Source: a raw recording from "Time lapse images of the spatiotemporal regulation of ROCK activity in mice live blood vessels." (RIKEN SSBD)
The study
Subcutaneous arterioles of living mice were imaged by two-photon microscopy before and after focal laser ablation, a model of vasospasm. Mice carried FRET biosensors for ROCK, ERK or PKA, or a calcium sensor in smooth muscle; some received fasudil, hexamethonium, atropine or PBS.

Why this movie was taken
It is one trial from the fasudil (ROCK inhibitor) group; the collection also has control and other drug groups for comparison. The drug was presumably given beforehand; dose unknown. Grey is tissue fluorescence, the sum of two near-identical emission channels (probably a widely expressed FRET biosensor, label not recorded), showing structure, not enzyme activity. Blue is second-harmonic signal of collagen or striated muscle (inferred). Oblique streaks in the lumen are probably moving blood cells. Single optical plane, 169 x 106 µm, 103 frames 0.70 s apart, 0 to 71 s. Frames 1-50 are baseline; 51-90 are black, with no images. Ablation is inferred to fall in this gap and was not imaged; imaging resumes at frame 91 (63 s), leaving only about 8 s afterwards. The saved target, presumably the ablation site, is 53% across and 66% down. Spatially smoothed, fixed contrast, no motion or focus correction.

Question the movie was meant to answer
With fasudil given, does the arteriole's diameter or wall differ after ablation from baseline, and if so, where?

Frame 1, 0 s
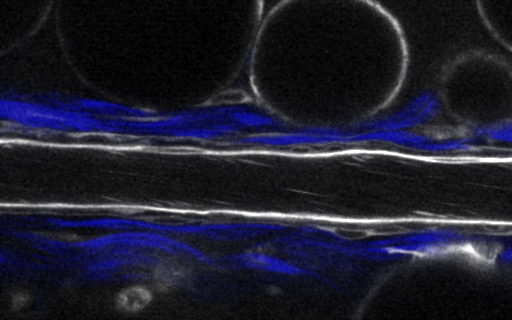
This is a small subcutaneous arteriole cut lengthwise in a living mouse, set in collagen and fat. Blood runs through a lumen about 20 µm wide, where oblique streaks, probably passing blood cells, suggest that flow is intact. The sharp bright line on each side marks the inner wall, probably endothelium and/or the elastic lamina. Outside it lies a thin, dimmer layer with elongated cell outlines, where smooth muscle would be expected. Second-harmonic bundles flanking the wall are most likely adventitial collagen, and the large dark spheres with thin rims are adipocytes, their cytoplasm pressed outward by lipid.

In arterioles generally, calcium drives smooth muscle contraction through myosin light-chain phosphorylation, and ROCK sustains it by inhibiting myosin phosphatase. Fasudil blocks ROCK, so it should weaken constriction. The experiment asks whether focal laser injury can still narrow this vessel; the saved target falls on the inner wall on one side, about midway along the segment.

At baseline the arteriole is open and nearly uniform in calibre, with no focal spasm. Its inner lines are smooth and gently curved rather than tightly folded, consistent with low or moderate tone, but one frame cannot attribute that to fasudil, and this signal does not report ROCK activity.

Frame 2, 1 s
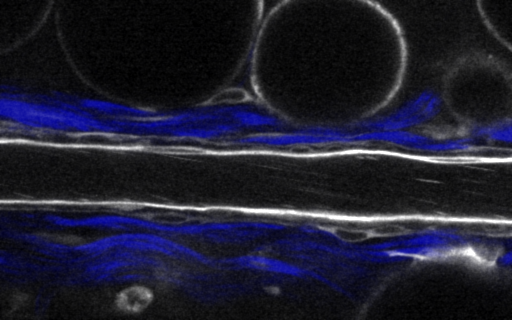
The arteriole remains open and perfused. Every streak in the lumen has been replaced by others at new positions, as expected if flowing blood cells renew within one 0.7 s frame, although streaks alone cannot give speed or direction.

The inner wall on the target side sits about 0.6 to 1.1 µm closer to the opposite wall along the whole segment, most at the end away from the bright adipocyte-associated tissue, while the opposite wall hardly moves. This is probably not a contraction. The collagen and bright tissue beyond this wall, which lay up to about 1 µm nearer the lumen a frame earlier, have meanwhile settled back. Because the image is built line by line, a brief passive jolt, perhaps from breathing, could displace the outer tissue in one frame and the wall in the next. The inner lines stay smooth, and a small round cell in the tissue beyond looks sharper, so depth also shifts slightly. A mouse pulse lasts only about 0.1 to 0.2 s in general and is caught at scattered phases, so it may add to the wobble. About 1 µm of apparent calibre change is therefore baseline variability, against which any change after ablation must be judged.

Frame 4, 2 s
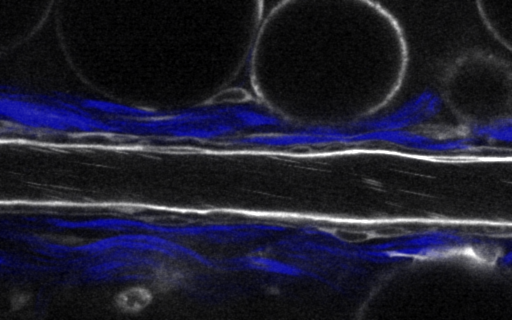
The arteriole stays open and perfused, and the inner wall on the target side moves back outward by roughly 0.4 to 0.8 µm, undoing most of the earlier inward shift. The end beside the bright adipocyte-associated tissue returns first, by 1.4 s, and the other end follows by 2 s. The opposite wall barely moves, and the lumen streaks are again replaced, consistent with continuing flow.

A reversal in about a second fits passive motion better than a cycle of smooth muscle contraction and relaxation, which generally takes seconds. The bright tissue beside the adipocyte hardly shifts in these frames, so the whole tissue has not slid sideways together. A brief in-plane jolt caught only while part of the wall was being scanned would give this local, staggered return. Pressure distension sampled at a different pulse phase, or a small out-of-plane shift, could add to it; the fading of a small body in the tissue beyond supports some change in depth. The inner lines remain smooth, with no sign of focal constriction.

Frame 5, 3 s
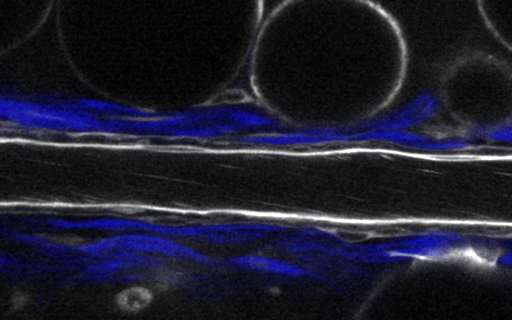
The arteriole stays open and perfused, and the lumen is wider by about 0.5 µm along the whole segment. Most of this comes from the wall opposite the target, which shifts outward by roughly 0.3 to 0.5 µm, while the target-side inner wall moves outward less, mainly at the end away from the bright adipocyte-associated tissue. The baseline wobble therefore isn't peculiar to the target side, which matters when judging any one-sided change after ablation.

The collagen outside the moving wall stays almost in place, so the thin layer between it and the inner line narrows slightly. Pressure distension compressing that layer would do this. A passive jolt reaching this wall as it was scanned would too, and a small depth shift may add to it, since a grey tissue patch outside the opposite wall fades. Active dilation is unlikely, since the change is only about 0.5 µm and appears within 0.7 s. The lumen streaks are again replaced, consistent with flow, and neither wall shows focal constriction.

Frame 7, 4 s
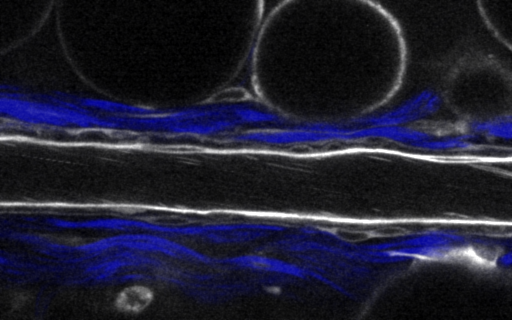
The arteriole remains open and perfused, and briefly looks wider: at 3.5 s the wall opposite the target moves outward by a further 0.3 to 0.7 µm along the whole segment, so the lumen gains about 0.6 µm. By 4 s this wall has settled back by about 0.8 µm at the end beside the bright adipocyte-associated tissue, and less at the other end. The target-side wall hardly moves. As the wall returns, the collagen just outside it shifts outward by roughly 1 µm, so the movement seems to pass from wall to surrounding tissue. A passive jolt caught at successive scan lines fits this better than dilation, which should involve both walls and last longer.

The outward-shifted collagen leaves more room between itself and the inner line, and a row of small domed profiles stands out there. Arteriolar smooth muscle generally wraps around the vessel, so a lengthwise cut would slice its cells crosswise and give such a row. These are probably smooth muscle cells, though no marker confirms it.

Near the same end, a broader streak appears in the lumen beside the opposite wall. It may be a larger cell near the wall, possibly a leukocyte, but one frame cannot show rolling or adhesion.

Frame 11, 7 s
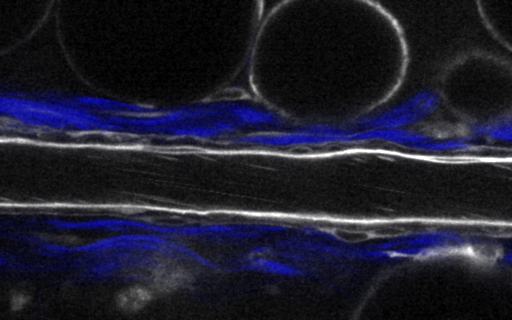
The arteriole holds its calibre while the tissue around it moves through the focal plane, mostly in the last 0.7 s. Beyond the target-side wall, the round cell blurs, the small body almost disappears, a diffuse patch appears and the collagen bundles thin out. The adipocyte on that side shows a different slice of its rim, and a small adipocyte across the vessel looks larger. Cells and fibres would not remodel together this fast, so a depth shift, perhaps from breathing or slow drift, is the likely cause.

Both inner walls stay within about 0.5 µm of their earlier positions. If the plane lies near the vessel's midline, as this suggests, a small depth shift would barely change the lumen's apparent width, so calibre is a safer readout here than the surrounding tissue.

The broad streak beside the opposite wall is gone by the next frame, which argues against a firmly adherent leukocyte. Other streaks keep renewing, consistent with continued flow.

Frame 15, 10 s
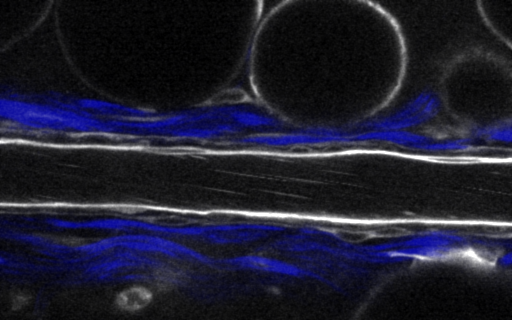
The arteriole holds its calibre while the tissue beyond its target-side wall returns towards the slice seen before 7 s. That tissue stays almost unchanged until about 9 s, then shifts within one frame: the collagen bundles fill out, the diffuse patch fades, the small body reappears and the round cell sharpens. The reversal argues against the steady drift I allowed at 7 s and favours intermittent movement, such as breathing or a muscle twitch.

The elongated cell just outside the wall now shows a thinner profile with less of its dark centre, probably the nucleus. This fits a different slice through the cell better than a shape change, since its surroundings change together.

Both inner walls stay smooth and within about 0.5 µm of their positions at 7 s, which strengthens the case that the plane lies near the vessel's midline. Renewed lumen streaks are consistent with continuing flow, and there is no sign of spontaneous constriction.

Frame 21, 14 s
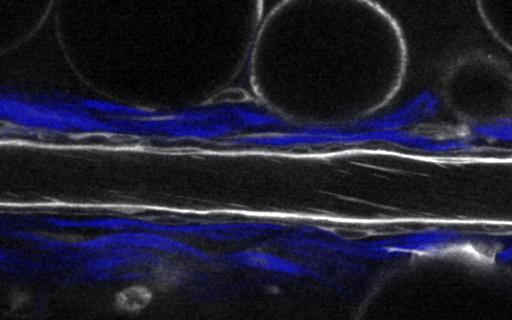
The arteriole holds its calibre and keeps flowing until the last 0.7 s, when the target-side inner wall moves inward by about 0.3 µm toward the end beside the bright adipocyte-associated tissue. That tissue and the nearby collagen move the same way by about 0.6 to 1.1 µm, and the lens-shaped cell profile caught between them and the wall flattens. The outer tissue moves farther than the wall, so it is probably pushing inward from outside rather than the wall narrowing by its own smooth muscle.

The round cell, farther from the vessel, made a similar shift of roughly 1 µm at about 11 to 13 s and was back by 14 s. The same small jolt therefore seems to be caught in one layer after another. The grey patch beyond the opposite wall also takes on a streaky, brighter-ended form, as it did briefly near 10.5 s, so depth changes too. The inward step resembles the one at 1 s, suggesting recurrent motion such as breathing.

A broad bundle of streaks crosses the lumen near the target-side wall at about 10.5 s and is gone one frame later. It may be a large cell or a cluster in transit, but there is no evidence of adhesion.

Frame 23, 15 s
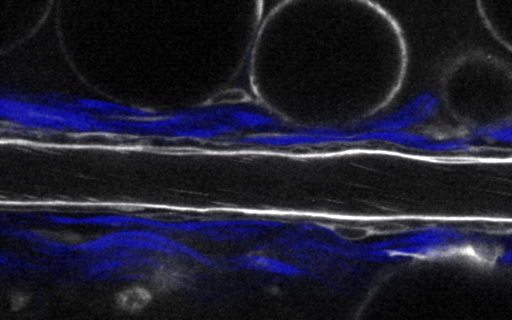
The arteriole stays open and perfused, but the lumen narrows by about 0.6 µm in the last 0.7 s, because the target-side inner wall moves toward it by roughly 0.5 to 0.7 µm, most beside the bright adipocyte-associated tissue. The opposite wall hardly moves. The near edge of the bright tissue meanwhile returns outward by about 1 µm, so the wall layers on this side separate slightly and the lens-shaped cell profile between them reopens a little.

The outer tissue shifted first, at 14 s, and the inner wall follows now, as if one small jolt were being caught later in its course. That fits passive motion, as at 1 s, better than smooth muscle contraction, which should draw in both walls. A fall in pressure should also affect both. Depth changes as well: the small body beyond fades, the round cell blurs, the diffuse patch strengthens and the grey patch across the vessel loses its bright end. Earlier, however, the same change in view at 7 s came without narrowing, so depth alone explains the wall shift poorly.

The inner lines remain smooth, so nothing indicates focal constriction. The prominent lumen streaks give way to fainter ones, consistent with continued flow.

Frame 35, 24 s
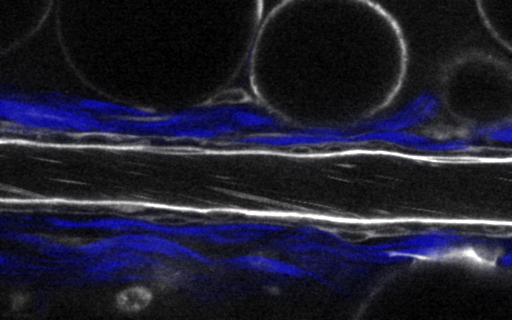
The arteriole looks narrower by about 1 µm for some 7 s, from 15 to 22 s, and by up to 1.6 µm beside the bright adipocyte-associated tissue, before recovering most of its calibre by 24 s. Only the target-side wall takes part: its inner line and the cells and collagen just outside it sit 1 µm or more inward together, while the opposite wall stays within about 0.3 µm. Contracting smooth muscle would be expected to draw in both sides and thicken the wall. A passive push on this side fits better. Breathing under anaesthesia can be faster than one breath per second, depending on the agent [PMC10911610; PMC8493718]; if it nearly matches the 0.7 s frame interval, each frame would catch this wall at the same moment of a breath, so a brief repeated jolt would look like a held shift.

Between 22 and 24 s the end beside the bright tissue returns outward by about 1 µm, while the opposite end stays in. The lens-shaped cell profile, which was taller during the inward shift, settles back towards its earlier height.

The depth view alternates throughout, with the diffuse patch strong at 15 to 17 s and 21 to 22 s and weak at 18 to 19 s, without matching changes in calibre. Broad streaks reappear near this wall at 24 s, possibly larger cells in transit; one frame cannot show adhesion.

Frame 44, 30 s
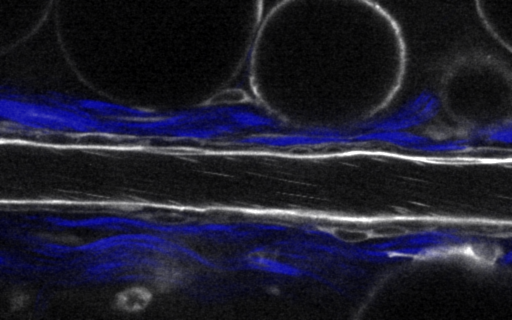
The arteriole returns to its baseline calibre by 25 s and holds it until about 29 s, then appears narrower by about 0.9 µm. The target-side inner wall moves inward by roughly 0.6 µm, first at the end away from the bright adipocyte-associated tissue at 29.4 s and along the whole segment by 30 s, while the opposite wall shifts inward by at most 0.4 µm. The target-side line also becomes broader and fuzzier, and the lens-shaped cell profile outside it remains open, with a large dark centre.

Smooth muscle contraction is unlikely to act this fast or so unevenly. The sequence reverses the one at 22 to 24 s, when the bright end was released before the other, so the same passive jolt has probably returned to this wall. Movement during the scan would also blur its line. Depth explains it less well: the diffuse patch beyond the target side was just as strong a frame earlier, when the bright end was not yet narrowed.

The broad streaks seen at 24 s are gone by the next frame, so they were probably cells in transit rather than adherent ones. Fine streaks keep renewing, consistent with flow.

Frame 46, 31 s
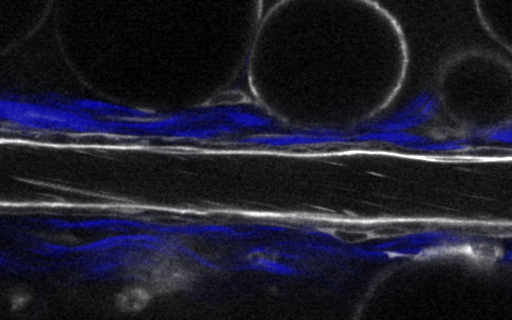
The arteriole regains all of the calibre it seemed to lose at 30 s: the target-side inner wall shifts outward by about 0.6 to 0.9 µm along the segment and the opposite wall by about 0.1 to 0.6 µm, both mainly in the first 0.7 s. A dip lasting one or two frames fits passive motion or a pressure phase better than the start of a smooth muscle constriction.

The tissue's depth state again fails to predict calibre. The diffuse patch beyond the target side strengthens further, the round cell blurs and the small body fades, yet the lumen widens.

Short streaks lie beside the target-side wall in all three frames, each time farther from the bright adipocyte-associated tissue. They are unlikely to be one creeping cell. A leukocyte rolling at the 10 to 15 µm/s this would need should appear as a compact spot, because it would barely move while it was scanned, whereas these are drawn out obliquely like the other streaks. They are probably separate cells in the slower flow near the wall. A long double streak also appears near this wall in the last frame, probably a cell or cluster in transit.

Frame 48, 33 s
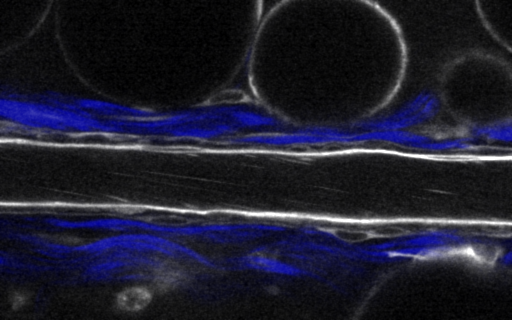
The arteriole stays open and perfused, with an apparent widening of at most about 0.5 µm near the bright adipocyte-associated tissue. This comes almost entirely from the wall opposite the target, which shifts outward, while the target-side inner line stays in place and sharpens, mainly in the first 0.7 s. In that same step the tissue beyond it returns to its other recurring view: the diffuse patch fades, the collagen bundles fill out and the round cell sharpens. A new depth, cutting the wall more squarely, could explain the sharper line, and the small shift of the opposite wall lies within the baseline wobble. Neither needs smooth muscle relaxation.

The round cell, about 11 µm across, now shows a bright rim and a mottled interior. It is probably a resident immune or connective tissue cell, although no marker identifies it.

The streaks seen beside the target-side wall at 31 s do not persist, and the double streak is also gone by the next frame, as expected for cells in transit.

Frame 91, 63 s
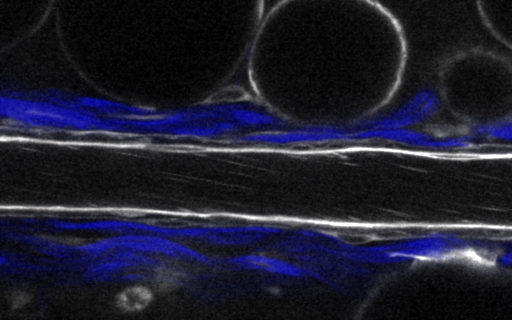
The arteriole is wider when imaging resumes, with no sign of spasm. Its lumen has gained about 2 µm, roughly 10%, along the whole segment, beyond the wobble of about 1 µm seen at baseline. The target-side inner wall lies about 1 to 1.5 µm farther out and the opposite wall about 0.5 to 1 µm.

The round cell, the collagen and most adipocyte outlines look nearly as before, so a depth shift alone is a poor explanation. The cell layer outside the target-side wall is slightly thinner and its profiles flatter, as expected if the wall stretches around a larger lumen. Smooth muscle relaxation or higher pressure could produce this. Because the change built up unseen over 30 s, neither its timing nor its cause, whether injury, fasudil or circulation, can be assigned.

The inner line runs unbroken past the target, and the widening does not centre there, so damage is not evident in this plane. New lumen streaks are consistent with continued flow.

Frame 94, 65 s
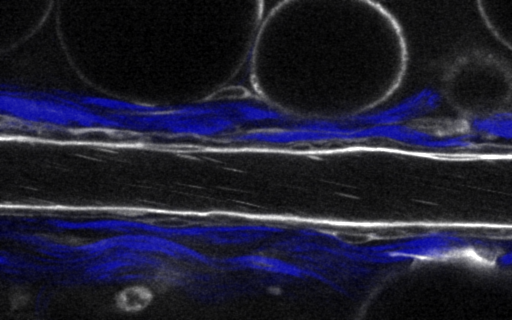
The arteriole keeps most of its wider calibre over these two seconds, and it stays about 2 µm wider than at baseline. The widening is therefore not a single pulse peak or one displaced frame. It has begun to ease slightly: the target-side inner wall moves inward by about 0.3 µm along the segment, while the opposite wall moves less. A lower smooth muscle tone or a sustained higher pressure would fit, and the vessel shows no delayed constriction so far.

In the last 0.7 s, the grey patch beyond the opposite wall sharpens and gains its bright end, the domed wall profiles on that side stand out, and the small adipocyte blurs. The collagen just outside that wall also moves outward by about 1 µm. These are the familiar shifts in depth and tissue position, and calibre barely changes with them, which supports a real widening.

At 64 s a few short, bright bodies lie beside the target-side wall, roughly 40 µm from the target, and they are gone one frame later. They are probably cells in transit. The lumen shows no lasting clot or adherent cells at the target, and renewed streaks are consistent with continued flow.

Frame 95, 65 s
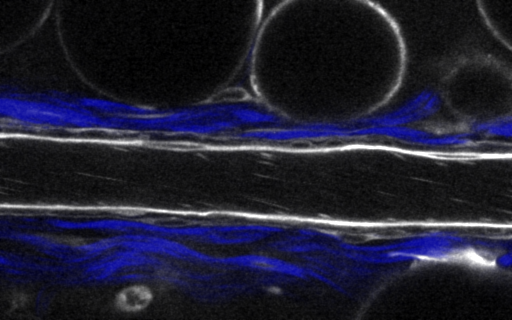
The arteriole stays wide and perfused, with no sign of delayed constriction, and looks a further 0.3 to 0.9 µm wider. The wall opposite the target lies about 0.9 µm farther out at the end away from the bright adipocyte-associated tissue and about 0.3 to 0.7 µm elsewhere, while the target-side inner wall edges inward by about 0.1 µm. The collagen just beyond the opposite wall was already displaced outward at 65 s and still is, so the wall is probably caught by the same passive jolt that moved it alone at 3 to 4 s. Further relaxation should have moved both walls. The tissue also switches view: the grey patch beyond the opposite wall fades, the small adipocyte's outline changes and the small body on the target side sharpens.

Several short bodies now lie against the target-side wall, about 15 to 70 µm from the target toward the bright tissue, and short, steep streaks hug the opposite wall. Blood generally moves slowest beside the wall, so these are probably slow-moving cells, perhaps leukocytes or platelets. Their presence along both walls argues against a response confined to the injury, and one frame cannot show adhesion. No clot is visible at the target.

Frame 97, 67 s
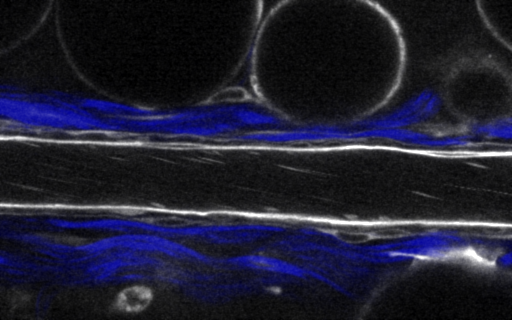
The arteriole stays wide and perfused, with no constriction spreading from the target, but the widening is easing. The target-side inner wall moves inward by a further 0.2 to 0.4 µm along the segment, continuing its slow return since 63 s. The wall opposite the target tilts: it moves inward by roughly 0.6 µm at the end away from the bright adipocyte-associated tissue and outward by about 0.5 µm at the other end. The collagen beyond it settles back inward over the same frames. Opposite shifts along one smooth wall fit a passive jolt passing through better than smooth muscle contraction. The slow return of the other wall looks different, and could reflect recovering tone or falling pressure. The depth view changes only briefly: the diffuse patch strengthens and the small body fades at 66 s, and both revert by 67 s.

Short bodies along the target-side wall mostly change position each frame, so most are probably cells in transit. One, about 25 µm from the target, appears in the same place at 66 and 67 s: either brief retention or chance replacement. Another lies at the target at 67 s, where one frame cannot show adhesion. The short bodies along the opposite wall have gone, and no clot is visible.

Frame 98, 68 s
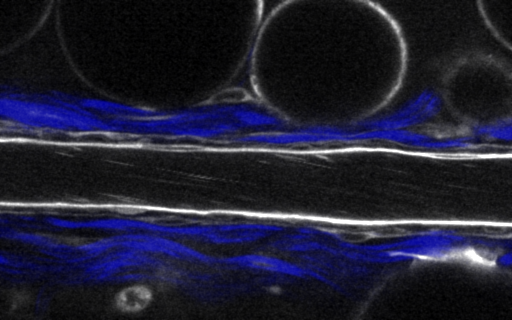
The arteriole stays perfused and narrows by about 1 µm along the whole segment, giving back nearly half of the widening seen at 63 s. The wall opposite the target shifts inward by 0.7 to 0.8 µm and the target-side inner wall by 0.2 to 0.5 µm. The adjacent collagen moves in with the opposite wall, and the cell layer between them does not visibly thicken, so much of that wall's step is probably passive release from the jolt of the last few frames. The target-side wall is different. It has moved inward steadily since 63 s and now lies only about 0.4 µm outside its baseline position, compared with 1.4 µm then, with the layer outside it thickening again. The vessel is probably losing its extra calibre, through falling pressure or recovering smooth muscle tone, without any focus at the target.

Both the short body at the target and the one that seemed to stay about 25 µm away are gone. Firm adhesion is therefore unlikely; they were probably transiting or only briefly held cells. New streaks are consistent with continued flow, and no clot is visible at the target.

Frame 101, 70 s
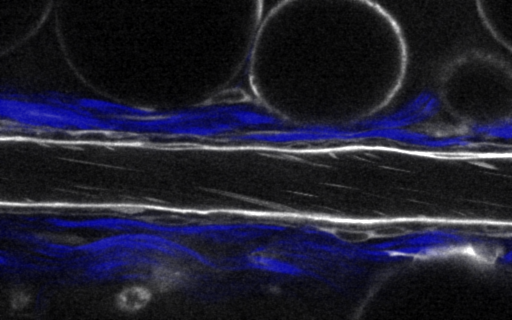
The arteriole keeps flowing and its lumen still measures just over 1 µm wider than at baseline, but its target-side inner wall has now returned to its baseline position, completing the slow inward movement seen since 63 s. The remaining widening lies entirely at the opposite wall, which moves outward by about 0.2 to 0.6 µm over these frames. That wall made a similar solitary shift at 3 to 4 s, before ablation, so this part is probably a passive displacement rather than distension. The true recovery of calibre may therefore be further along than the lumen width suggests, and neither rising tone nor falling pressure can be excluded as its cause.

The lens-shaped cell profile outside the target-side wall shows a larger dark centre. Contraction could thicken the wall, but its height changes by only about 0.1 µm, and the lumen does not narrow focally here.

By 70 s the diffuse patch strengthens and the small body fades, so depth also changes. A long, broad streak ends about 10 µm from the target in that frame, probably a cell in transit; adhesion cannot be judged.

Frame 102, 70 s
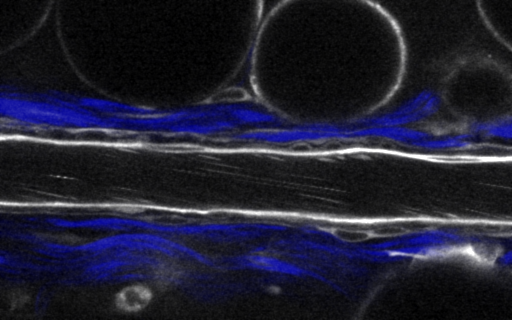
The arteriole stays perfused but narrows by about 1 µm along the half beside the bright adipocyte-associated tissue, within one frame, while the far end keeps its calibre. The wall opposite the target moves inward and the target-side wall holds still at its baseline position. The collagen beyond the moving wall shifts outward by about 0.7 µm at the same time, so the cell layer between them looks about 1 µm thicker and its domed profiles stand out. Contracting smooth muscle could thicken the layer, but it would not push collagen away while drawing in only part of one wall. The same combination appeared before ablation at 4 s. The jolt has probably left the wall and reached the tissue outside it, and the half of the lumen it has released lies within about 0.5 µm of its baseline width. A small rise in tone cannot be excluded. The depth view changes too: the small body sharpens, the diffuse patch fades and the small adipocyte's outline shifts.

The broad streak near the target is gone, the inner line there is unbroken and no clot is visible.

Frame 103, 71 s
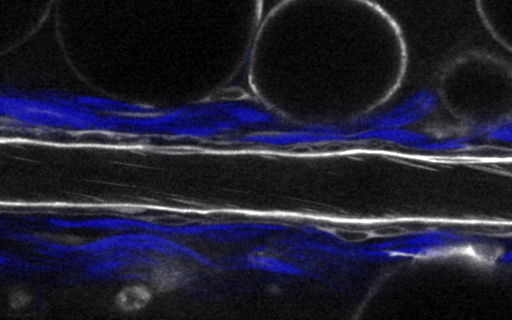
The arteriole stays open and perfused, and the narrowing now reaches the other half of the segment, so its calibre is back to baseline along its whole length. Away from the bright adipocyte-associated tissue, the wall opposite the target moves inward by about 0.6 to 0.8 µm, while the target-side wall does not move. The half that narrowed at 70 s stays at its baseline width.

The collagen just beyond the opposite wall is still displaced outward, now a little farther from the vessel, so the jolt appears to have passed out of the wall and left it at rest. The final step is therefore probably passive, whereas the target-side wall's return over the preceding seconds was gradual. The tissue has also switched view: the diffuse patch strengthens and the small body fades, while the lens-shaped profile keeps its shape. Lower pressure or recovering smooth muscle tone could both explain the loss of the earlier widening; the movie cannot separate them.

New long streaks beside the opposite wall are probably cells in transit. The inner line at the target is unbroken, without visible clot.

This frame ends the recording. Over 8 s it shows a modest widening that disappears, without focal spasm.

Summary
A subcutaneous arteriole sets its blood flow through its calibre: smooth muscle tone pulls inward and blood pressure pushes outward. Calcium generally starts contraction and ROCK sustains it, so fasudil should weaken constriction, although this signal does not report ROCK.

During the imaged baseline (0 to about 34 s) the arteriole stayed open, about 20 µm wide, with renewing lumen streaks consistent with flow. Its walls wobbled by about 1 µm, usually one at a time: the opposite wall moved outward at 3 to 4 s and the target-side wall inward from 15 to 22 s. Both fit one small passive jolt, probably a breath nearly in step with the 0.7 s frames, caught in one tissue layer after another as the image was scanned. Depth also alternated, but calibre did not follow it. No true constriction appeared.

When imaging resumed at 63 s, the lumen was about 2 µm (10 to 11%) wider along the whole segment, and both walls had moved out. The target-side wall then returned steadily, from 1.4 µm outside its baseline position at 63 s to 0.4 µm at 68 s and zero by 70 s. The opposite wall returned less evenly because the jolt crossed it. By 71 s calibre was back to baseline. No focal spasm, visible clot or wall break appeared.

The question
Partly answered. After the pause the arteriole is briefly and diffusely wider, not centred on the target, and the layer outside the target-side wall is thinner, about 3.8 instead of 4.6 µm. Both changes fade within 8 s. The wall at the target remains smooth and unbroken in this plane. Two control trials of the same collection look different when imaging resumes: one arteriole had closed from about 20 µm to a few µm and later largely reopened, with a break in the wall at the target, and the other had narrowed more modestly, with a clump growing at the target. The lack of spasm here is in the direction expected for fasudil, but the vessels are not matched, the pause here is about twice as long, and no injury mark is visible, so the ablation may have missed or lie outside this plane. The immediate response and any later spasm were not imaged.

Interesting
1. The widening relaxes gradually over about 7 s. This could be a pressure change, vasomotion or recovering smooth muscle tone; arterioles in the ear of conscious mice can oscillate at up to about 0.25 Hz [PMC4188025]. Depth alone is unlikely: in a round vessel it would require a shift of roughly 5 µm, yet the round cell about 11 µm across remains recognisable. I am fairly sure of the widening, but not of its cause. Longer volumetric imaging with blood pressure, smooth muscle calcium and sham ablation would test it.

2. The layer outside the target-side wall thins with the widening and regains most of its thickness, about 4.4 µm, by 71 s. A wall stretched around a larger lumen would do this. Confidence is moderate, because passive tissue shifts change the same layer by up to about 0.4 µm. A smooth muscle marker and controlled pressure changes would help.

3. Short bodies gathered along the target-side wall at 65 to 67 s, then left. They may be briefly slowed leukocytes or platelets. They also lay along the opposite wall, which weakens any link to injury, so confidence is low. Labelled cells and fast line scans would test this.

